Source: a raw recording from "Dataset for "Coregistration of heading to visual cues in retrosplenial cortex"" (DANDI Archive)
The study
Awake mice are head-fixed under a two-photon microscope inside a round, air-floated chamber with visual cues on its wall. The authors image calcium activity in retrosplenial cortex, in local excitatory neurons or incoming axons, to ask how this cortex relates the sense of heading to visual landmarks.

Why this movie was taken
It is one of many recordings, not chosen for what it shows, and may be uneventful. A motor turns wall and floor around female mouse SKKS091; this is the first rotation block, lit according to the protocol. Excitatory neurons express GCaMP6s (Slc17a7-Cre transgenic), which brightens when calcium rises with firing. The single grey panel is fluorescence; pixels are 1.36 µm, so the field is about 650 µm wide. The 150 frames run from 0 to 59.6 s, 0.4 s apart, each averaging four raw frames (10 frames/s as in the paper; the file states about 20). Full turns end at 18.6, 37.0 and 55.5 s; cue positions were not recorded. The image is a central crop, reduced, lightly smoothed and shown at fixed contrast. Sideways motion was corrected, but focus shifts remain; no bleaching correction is stated. Averaging blurs fast events, and the picture may be rotated or mirrored.

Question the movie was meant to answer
Does the activity of individual neurons vary with heading relative to the chamber, and if so, how?

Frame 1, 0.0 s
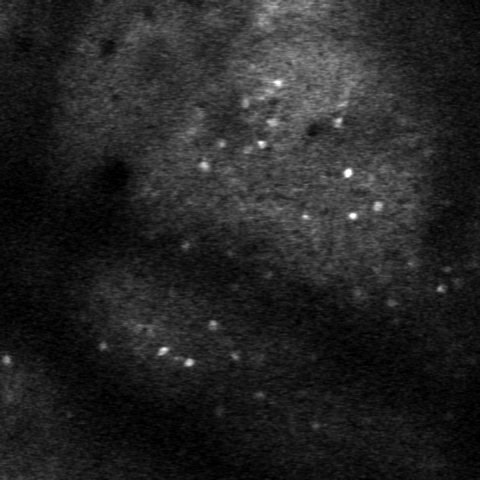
Retrosplenial cortex is being filmed in an awake mouse, where excitatory neurons combine visual input with signals about head direction and self-motion, helping the animal anchor its sense of heading to landmarks. In these neurons, spikes open voltage-gated calcium channels; the calcium that enters binds GCaMP6s, which brightens within a few hundred milliseconds and fades over a second or more. Here the motor turns wall and floor around a fixed head, so the visual scene sweeps past while the vestibular organs should report no head turn. A neuron tuned to heading relative to the chamber should therefore fire at the same phase of each turn, roughly every 18.5 s.

At the start, about two dozen cell bodies, each some 10–15 µm across, stand out, and a handful are much brighter than the rest. These may be firing, or may simply hold more indicator or resting calcium; one frame cannot separate these. Most excitatory neurons are probably near resting calcium and merge into the haze of labelled dendrites and axons (neuropil). The small dark holes and the broad dark band between the two cell groups are probably blood vessels and their shadows, so dimness there need not mean silent neurons.

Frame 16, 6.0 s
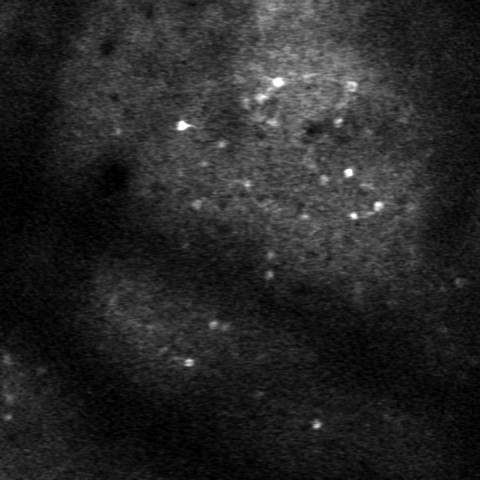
Different excitatory neurons are now carrying high calcium: some cells have fallen quiet while others have begun firing, about a third of the way through the first turn. The clearest recruit, at the edge of the upper group, is lost in the neuropil until about 3 s, appears at 4 s and is intensely bright by 6 s, with a short process, probably a dendrite, lit beside it. A climb over about 2 s suggests repeated spikes adding calcium faster than it is cleared. A cell low in the field also brightens, more modestly.

Meanwhile, one of the bright pair in the lower group and several upper-group cells fade within 2–4 s, as expected when firing stops and GCaMP6s releases calcium. One upper-group cell stays bright throughout, which could be sustained firing or high baseline fluorescence.

The imaging plane also moves a little. The probable vessel hole is elongated at first, compact at 4.8 s and elongated again at 6.0 s, and the cell beside it dims and returns in step, so some of this turnover is refocusing. The recruit's climb and the lower-group cell's decline run steadily through both shifts and are better attributed to calcium. Heading tuning is possible, but spontaneous activity or arousal could do the same; only later turns can tell.

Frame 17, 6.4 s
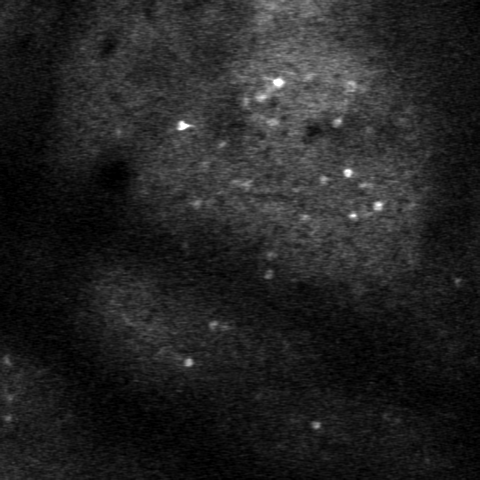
The same excitatory neurons stay active, with no clear new recruit, as expected over 0.4 s: GCaMP6s takes longer than this to release its calcium, so even a cell that has just stopped firing would still glow. The strong recruit at the edge of the upper group and its short process remain intensely bright, but at this display contrast both may be clipped, so continued firing and the start of decay look alike.

Several other neurons look slightly dimmer, including the ring-shaped cell at the far edge of the upper group and the one low in the field, and the fine process between two neighbouring bright cells is harder to see. Such small, scattered losses, with thin processes softening too, fit a slight focus shift or noise as well as falling calcium, so they are not evidence that these cells fell silent together.

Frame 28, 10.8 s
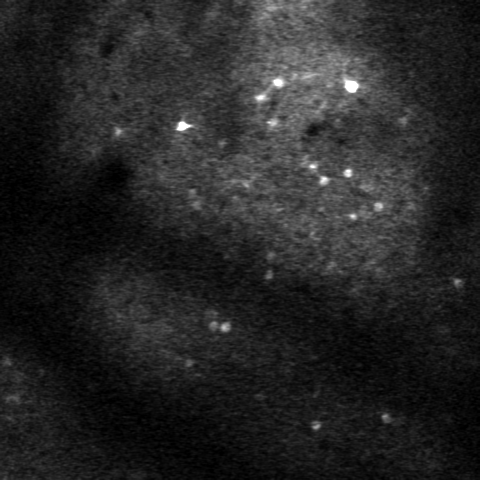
The set of active excitatory neurons keeps turning over as the chamber passes half a turn. The ring-shaped cell at the far edge of the upper group, a dim outline until about 8 s because GCaMP6s is largely excluded from the nucleus, jumps to intense brightness at 8.4 s and remains so. A rise within 0.4 s suggests a strong burst, and the sustained glow suggests continued firing, though clipping could hide early decay. The early recruit rebounds in the same frame, after dimming at 8 s, and so does the dimmer member of the lower pair, so a small refocusing probably sharpened the onset.

Other cells join more gradually: two neighbours in the middle of the upper group by 10 s, and another low in the field. The upper-group cell that was bright from the start fades to about a quarter of its strength by 9.6 s, then recovers sharply at 10.4 s, perhaps with a second bout of spikes.

Meanwhile, the cell beside the small dark hole and the lower-group cell below the pair fade. Opposite changes rule out simple blurring of the whole field, but a move to a different depth would lose some cells and gain others in just this way. Staggered onsets could reflect different preferred headings, but one partial turn cannot separate this from spontaneous activity.

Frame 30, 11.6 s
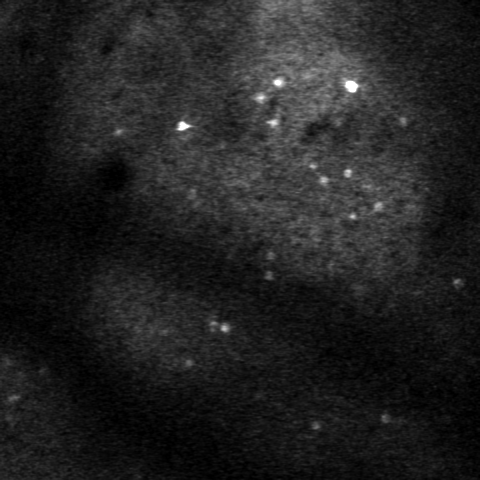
The two most strongly active excitatory neurons still hold high calcium, while several others dim within 0.8 s, and not all of that dimming need mean that firing has stopped. The two neighbours in the middle of the upper group, recruited by about 10 s, fade step by step, which is fast but plausible for GCaMP6s after a short bout of spikes.

However, the dimmer member of the lower pair and both cells low in the field weaken too, and the fine process in the upper group disappears as one of the cells beside it blurs. The probable vessel hole also changes from compact to elongated, so the imaging plane has probably shifted slightly in depth.

One cell between that pair and the hole goes the other way, brightening by 11.2 s with a short process showing. It may have fired, or the shift may have brought more of it into focus. No clear new burst appears, so this interval adds little about heading.

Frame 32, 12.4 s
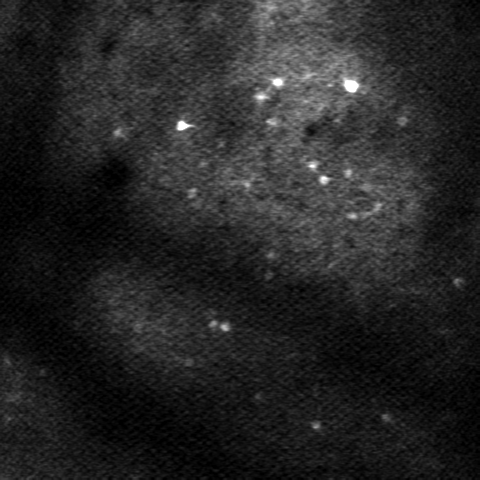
Much of this apparent reshuffling of active neurons is probably the imaging plane returning toward its earlier depth, rather than many cells changing their firing at once. The probable vessel hole is compact again by 12.0 s, and the fine process between two bright upper-group cells, probably a dendrite or axon, reappears. Meanwhile, the cell between that pair and the hole dims and loses its short process, so its earlier brightening was probably the shift bringing it into focus rather than a burst.

The two neighbours in the middle of the upper group brighten one after the other, the first by 12.0 s and the second by 12.4 s. That stagger leaves room for renewed spiking, but refocusing could explain much of it, and I now trust their recent fade less as a sign that firing stopped. The two strongest cells stay intensely bright through both shifts, consistent with sustained high calcium, though clipping hides any modest change.

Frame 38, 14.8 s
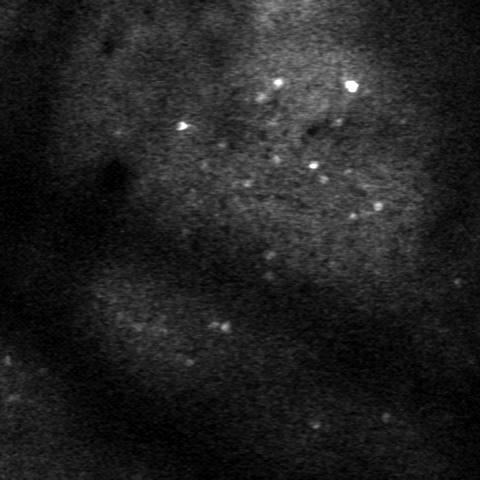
One upper-group excitatory neuron probably fires a new burst about three-quarters of the way through the first turn. The mid-group neighbours first dim together until 13.2 s; then one becomes intensely bright by 13.6 s and stays so, while its partner, about 25 µm away, remains weak. The jump within 0.4 s fits a burst adding calcium faster than it is cleared, and the partner's failure to follow suggests that the two are not driven together.

A cell toward the lower edge of the group rises from 13.6 s, peaks at 14.0 s and then eases. It could be a brief burst, but three fainter cells, including the one beside the vessel hole, emerge at the same moment and the hole elongates. A depth shift would explain them, and may explain much of this peak too. The mid-group burster's sharp onset may also owe something to the shift, though its persistence favours calcium.

The early recruit with the short process weakens from about 14.0 s, perhaps as its firing slows, although defocus may contribute. The ring-shaped cell stays intensely bright. If the new activity reflects heading, it should recur near 32 and 51 s.

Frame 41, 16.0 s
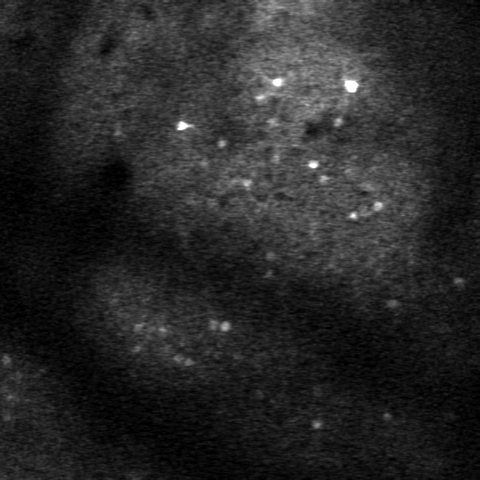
Much of this interval's reshuffling is probably another small depth shift, with at most one or two excitatory neurons adding spikes. Several faint cells in the lower group and an isolated one beyond the edge of the upper group come into view by 16.0 s, while the vessel hole widens and other small dark gaps appear in the neuropil. Independent neurons would be unlikely to start firing just as vessel outlines change.

The best candidate for real firing is the smaller of two neighbours near the lower edge of the upper group. It brightens by 15.6 s and stays bright. Its neighbour, about 40 µm away, dips at 15.2 s and is back to its earlier brightness by 16.0 s, so the two end up gaining together and refocusing could account for part of both.

The early recruit regains its brightness and its short process becomes clearer, so its dimming after 14.0 s may have been defocus rather than slower firing. The ring-shaped cell and the mid-group burster stay intensely bright, consistent with calcium remaining high for over two seconds after the latter's jump.

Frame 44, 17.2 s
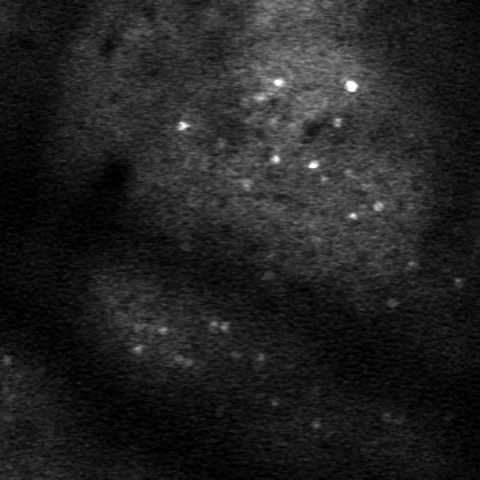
A new excitatory neuron in the middle of the upper group probably fires a burst late in the first turn. It is barely distinguishable from neuropil at 16.0 s, stands out at 16.4 s, is intensely bright by 16.8 s and slightly weaker at 17.2 s, as if repeated spikes added calcium over most of a second and then slowed. The earlier mid-group burster, about 50 µm away, brightens further over the same frames and eases with it, by roughly a quarter rather than more than twofold. The two may share some drive or some refocusing, but so small a shared change does not account for the new neuron's rise. If this neuron is tuned to heading, it should brighten again near 35 and 53 s.

The brighter member of the lower pair fades over 1.2 s to match its partner, only about 15 µm away, which weakens only a little. Falling calcium could do this, but if the two sit at slightly different depths a focus shift would too.

The early recruit also dims, and the vessel hole changes shape again, so the faint cells appearing in the lower group and the loss of another upper-group cell may partly reflect depth.

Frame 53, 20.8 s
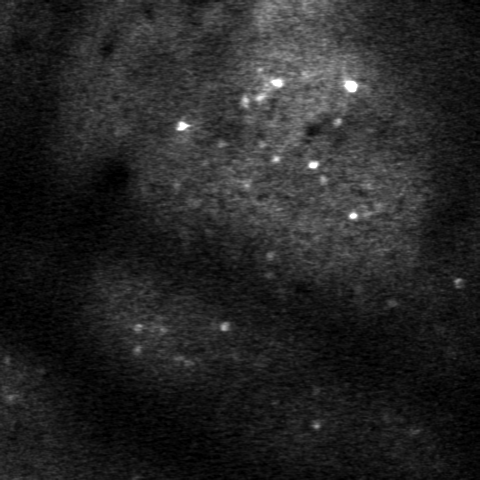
The first turn ends at 18.6 s, and the two strongest excitatory neurons still hold high calcium 2.2 s into the second. At this phase of the first turn, both were still lost in the neuropil, so heading alone does not explain their activity. Slower influences such as arousal, or firing unrelated to heading, may contribute. The ring-shaped cell has now been intensely bright for 12 s, far longer than GCaMP6s decay after one burst, so it probably keeps spiking.

The late mid-group burster fades from 17.6 s and is nearly lost by 20.0 s, while its bright neighbour persists. That is a plausible GCaMP6s decay after a short burst. Its return by 20.8 s, still well below its first peak, coincides with faint lower-group cells and the vessel-side cell reappearing, which suggests refocusing.

In the lower pair, one member nearly disappears by 19.2 s while the other roughly doubles in brightness. The vessel-side cell fades over the same second, so a depth shift probably contributes, though separate firing is possible.

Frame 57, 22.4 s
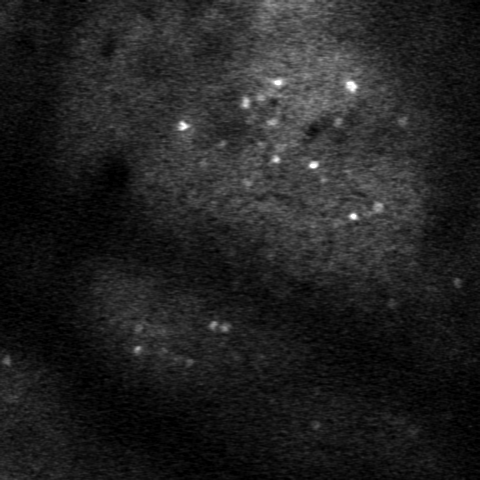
The late mid-group burster returns early in the second turn: by 21.2 s this excitatory neuron is as bright as at its first peak, then settles at a lower level through 22.4 s. Its first burst came near 16.8 s of a turn and this one comes about 2.6 s into the next, so a single preferred heading does not fit. Refocusing contributes, because the lower pair's missing member, both neighbours near the lower edge of the upper group, the vessel-side cell and a faint cell at the group's margin all strengthen at 21.2–21.6 s. Shared onsets favour a tissue depth shift over separate bursts, which also makes the pair member's earlier disappearance weaker evidence of silence.

The ring-shaped excitatory neuron dims from 21.6 s, after more than 12 s of high activity, and by 22.4 s its darker, indicator-poor nucleus shows through again. Slower firing is possible, but the same shift may contribute. The early recruit weakens too, about 3.8 s into this turn; at this phase of the first turn it was emerging, so its calcium is not simply repeating with heading. The long-lasting mid-group burster weakens only modestly.

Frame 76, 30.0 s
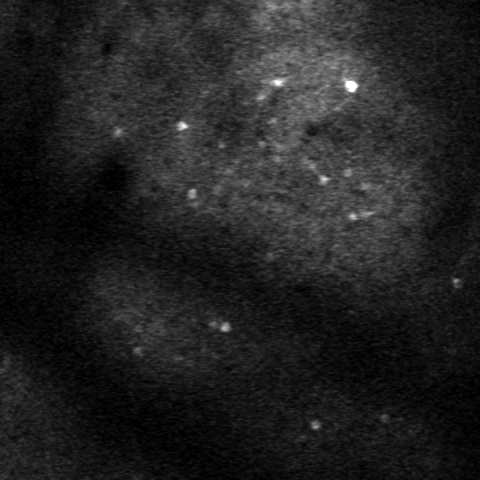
Two neighbouring excitatory neurons in the middle of the upper group trade activity halfway through the second turn. The burster that jumped at 13.6 s stays bright until 26.4 s, then fades to near the neuropil by 30.0 s, as expected when spiking stops and calcium is cleared. Its partner, 25 µm away, rises by 27.6 s and remains the brighter. Opposite changes so close together are hard to blame on neuropil or arousal alone, though a tilted depth shift could contribute. The partner's rise, about 9 s into this turn, comes near the phase of its first-turn rise by 10 s, a tentative hint of heading tuning.

The ring-shaped cell is intensely bright again by 23.6 s, so my reading that its firing was winding down looks wrong. At this phase of the first turn it was dim.

In the lower pair, the member that led at 21.6 s fades while the other stays bright. New thin processes near several upper-group cells suggest that the focal plane moved too.

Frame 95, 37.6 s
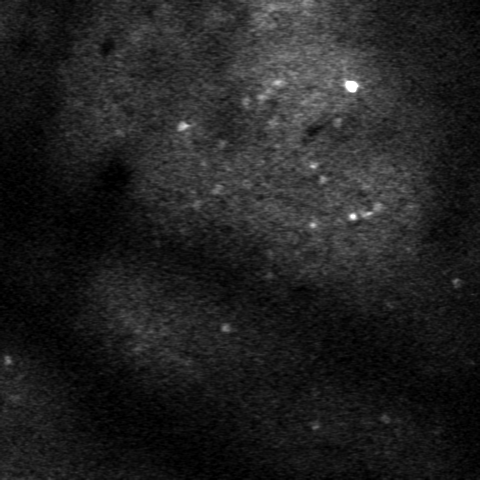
The mid-group burster again shows high calcium about two-thirds of the way through a turn, the first good match to a prediction. This excitatory neuron is near the neuropil at 30.0 s, bright by 30.4 s and at its peak at 31.6 s, 13.0 s into the turn; its first-turn jump came at 13.6 s. It then fades until 37.6 s, consistent with GCaMP6s clearing after a burst, whereas its first-turn signal lasted over 12 s. Its partner fades as it peaks. If the two lie at slightly different depths, a focus shift could mimic their exchange.

Both neurons near the group's lower edge strengthen between 31.2 and 32.8 s. The larger peaks 14.2 s into the turn, against 14.0 s in the first, another match, although it was bright at other headings too. The smaller dips and strengthens again by 35.6 s. The late burster stays at the neuropil level near 35 s, so its predicted return is not seen; another upper-group cell, nearly 90 µm away, brightens abruptly at 35.6 s instead.

The ring-shaped cell dims over about a second to a ring at 34.4 s and is bright again by 34.8 s. Both lower-edge neurons and another bright upper-group cell dip and recover with it, so a brief depth shift is the likelier cause. The vessel hole elongates from 35.2 s, so the fading early recruit and lower pair may partly reflect defocus.

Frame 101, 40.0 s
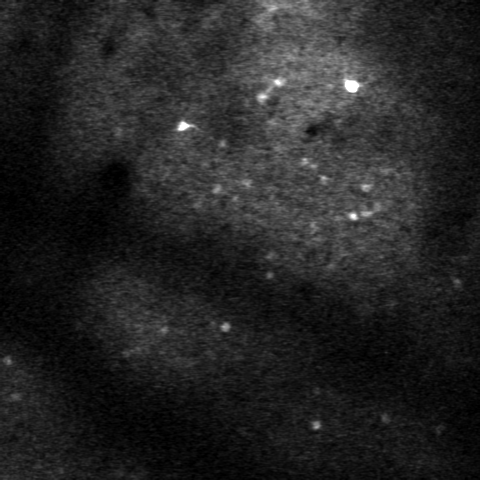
Refocusing probably explains much of the apparent recruitment as the third turn begins. The elongated vessel hole turns compact by 38.8 s, elongates briefly, and is compact again at 40.0 s. As it changes, the fine process joining two bright upper-group cells reappears and strengthens, while the vessel-side cell and another at the group's lower margin fade. Several other faint cells also emerge around 39.2–39.6 s. This pattern has accompanied earlier depth shifts.

The early recruit brightens steadily from about 38.8 s, and its short process is sharp by 40.0 s, 3 s into the turn. It was emerging at about this phase of the first turn but weakening in the second, so heading tuning remains unsupported. Its recovery with the refocusing supports defocus as part of its earlier fade, though new spikes may add calcium too.

The ring-shaped cell stays intensely bright throughout, now for about 5 s since its brief dip at 34.4 s, consistent with continued firing.

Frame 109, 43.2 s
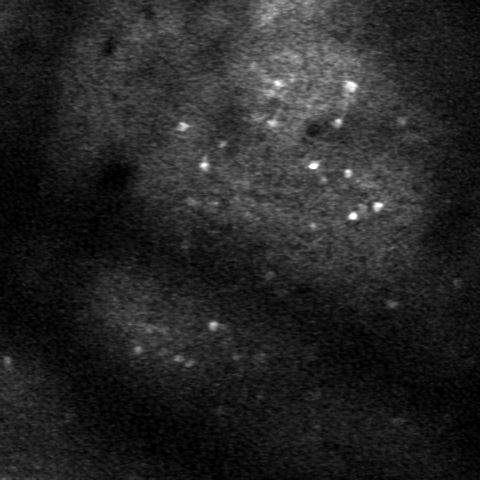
A depth shift probably replaces many of the visible excitatory neurons at 40.4–41.6 s, with some real firing on top. The linked pair's process and several faint cells disappear and the early recruit loses its short process, while the vessel-side cell and a fine process running toward the ring-shaped cell appear.

Two mid-group cells brighten sharply, one by 41.2 s and another, probably the earlier burster, by 41.6 s. If the burster really fired, it did so about 4.5 s into this turn, not near 13 s as in the first two, which weakens its case for heading tuning; the shift may instead have revealed it.

Later changes are better candidates for activity. One lower-pair member becomes distinctly brighter by 42.8 s, and the cell about 35 µm from the smaller lower-edge neuron strengthens into 43.2 s. The ring-shaped cell, still intense at 41.6 s, dims by 43.2 s, perhaps as its firing slows. It was dim early in the first turn and weakened slightly early in the second, but it also dipped nearly 16 s into the second, so heading modulation is only a weak possibility.

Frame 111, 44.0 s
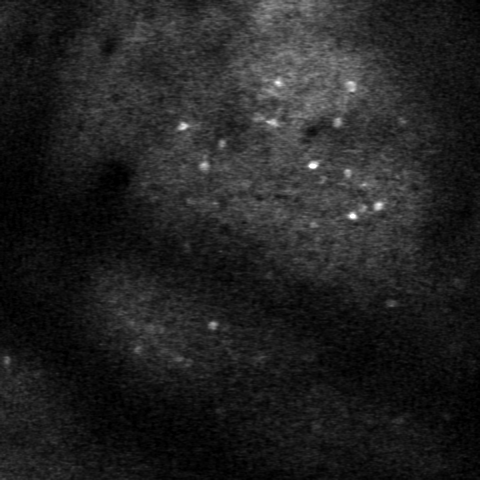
The ring-shaped excitatory neuron is still losing calcium, probably because its firing has slowed. It fades step by step, and by 44.0 s, 7 s into this turn, its indicator-poor nucleus shows again as a darker centre. It was also a dim outline at this phase of the first turn but bright in the second, so heading modulation remains only a weak possibility.

The early recruit and a mid-group cell near the burster also weaken, mostly after 43.6 s. Those drops could be GCaMP6s decay, but the recruit's short process fades with it, several faint lower-group cells soften and a small spot appears in the upper group, so defocus probably contributes.

The burster and the smaller lower-edge neuron stay intense, consistent with sustained high calcium. The burster has now been bright for over 2 s, well before its 13 s phase, further weakening the case for narrow heading tuning.

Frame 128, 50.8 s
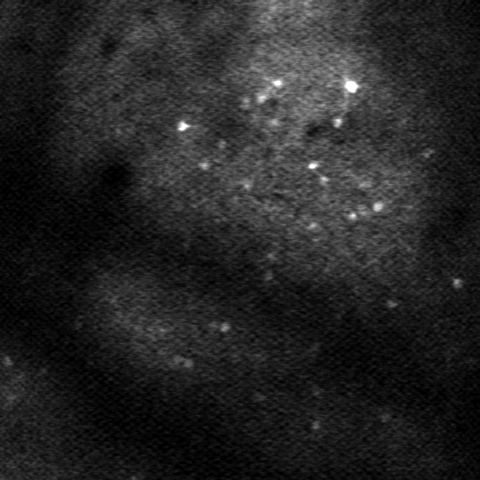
The burster's partner strengthens the case for heading modulation. This excitatory neuron emerges from 44.8 s and peaks at 46.0 s, about 9 s into this turn, near the phase of its rises in both earlier turns. The burster dims by 47.2 s, recovers unsteadily from 48.4 s and is bright at 50.8 s, near its earlier 13 s phase; its activity earlier this turn still argues against narrow tuning.

The partner's recurrence is not private. Two faint cells about 300 µm from it, on different sides of the field, brighten at 48–49.2 s, about 11–12 s into this turn, as they also did near 11 and 30 s, in the same part of each turn as the partner's earlier bright spells. Common drive could do this, but so could a change in the imaging plane that returns at the same phase of each turn.

The ring-shaped cell is at its dimmest near 45.2 s and intense from 46.8 s, suggesting sustained spiking. The linked upper pair's lower cell and their process return over the same frames, so refocusing probably sharpened the jump. Its earlier low points fell at different phases, so heading modulation looks unlikely.

The lower pair also hands over, its members lit together at 46.4 s before the second dominates. Meanwhile the smaller lower-edge neuron fades, consistent with calcium clearance or focus.

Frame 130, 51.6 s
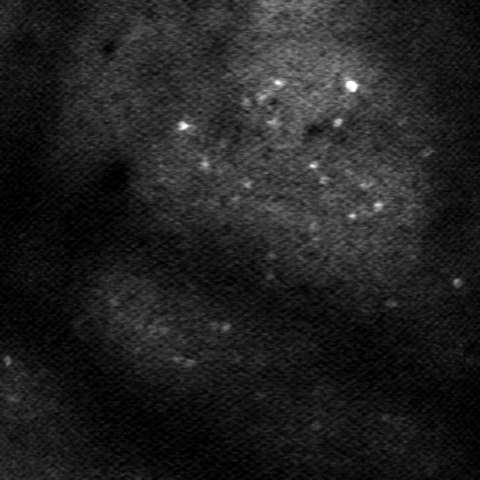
No excitatory neuron clearly starts a new burst about three-quarters of the way through the third turn; most changes look like another small depth shift. The linked upper pair's lower member fades over 0.8 s and their process softens, while the fine process between the ring-shaped cell and the vessel-side cell is lost by 51.6 s. A faint cell at the group's lower margin also blurs. Thin processes fading along with cell bodies fits defocus better than several neurons falling silent together.

The burster and its partner both weaken modestly. GCaMP6s decay after spiking slows could contribute, but this shared dimming says little about tuning. The ring-shaped cell and early recruit still hold high calcium, though clipping may hide small drops.

The larger lower-edge neuron, which peaked at 14.0 s in the first turn and 14.2 s into the second, is bright again here, highest at 50.8–51.2 s, about 14 s into this turn, and weaker at 51.6 s. Three peaks so close in phase are suggestive. However, it has been as bright at several other headings, and the vessel-side cell is at its brightest too, so focus may set the timing.

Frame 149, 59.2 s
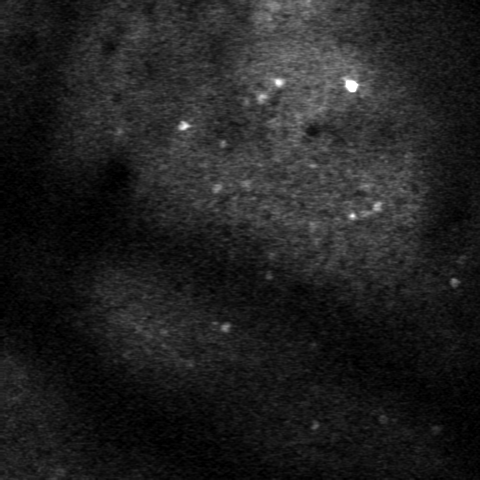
The smaller lower-edge neuron probably fires again late in the third turn. It brightens from 52.0 s, stays high from 53.2 to 55.6 s, then fades as GCaMP6s releases calcium. The vessel-side cell declines through most of this bright spell, so focus alone is a poor explanation. This onset, about 15 s into the turn, is close to its first-turn rise, while in the second turn it strengthened twice, near 13 and 17 s. That is a loose recurrence, and its bright spell near 6–7 s of this turn argues against a single narrow preference.

The burster peaks again at 52.4 s, then sinks to near the neuropil by 55.6 s, plausibly clearing calcium. The late burster stays at the neuropil level near 53 s, when it was due, so it has now failed to return in either later turn; the faint cell that emerges nearby at 52–53 s is the one that was brightest early in the movie.

As the vessel hole turns compact by 55.2 s, the vessel-side cell vanishes and the upper pair's process strengthens, so depth shifted too. The ring-shaped cell stays intense 3.7 s into the fourth turn. Three turns suggest heading modulation in a few neurons but cannot establish it.

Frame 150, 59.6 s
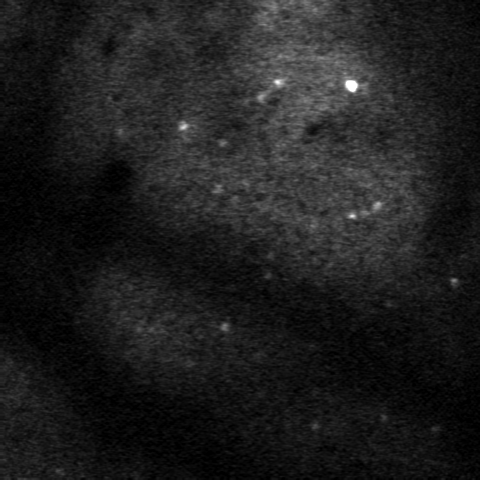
The excitatory neurons show no clear new burst in this last 0.4 s, 4.1 s into the fourth turn, and most of the change looks like one more small depth shift. The early recruit and its short process weaken together, and several faint cells soften as the vessel hole elongates. The linked upper pair dims while the process between them becomes clearer, which a change in the plane explains better than a shared fall in calcium.

The ring-shaped cell stays intense, consistent with continued spiking, though clipping could hide early decay. Its dimmest moments fell early in the first turn, nearly 16 s into the second and about 6–9 s into the third, so they follow no fixed heading.

The burster's partner and the two lower-edge neurons remain the candidates for heading modulation, each with some rises near the same phase in three turns. Shared changes with distant cells, shifting focus and so few turns leave this tentative.

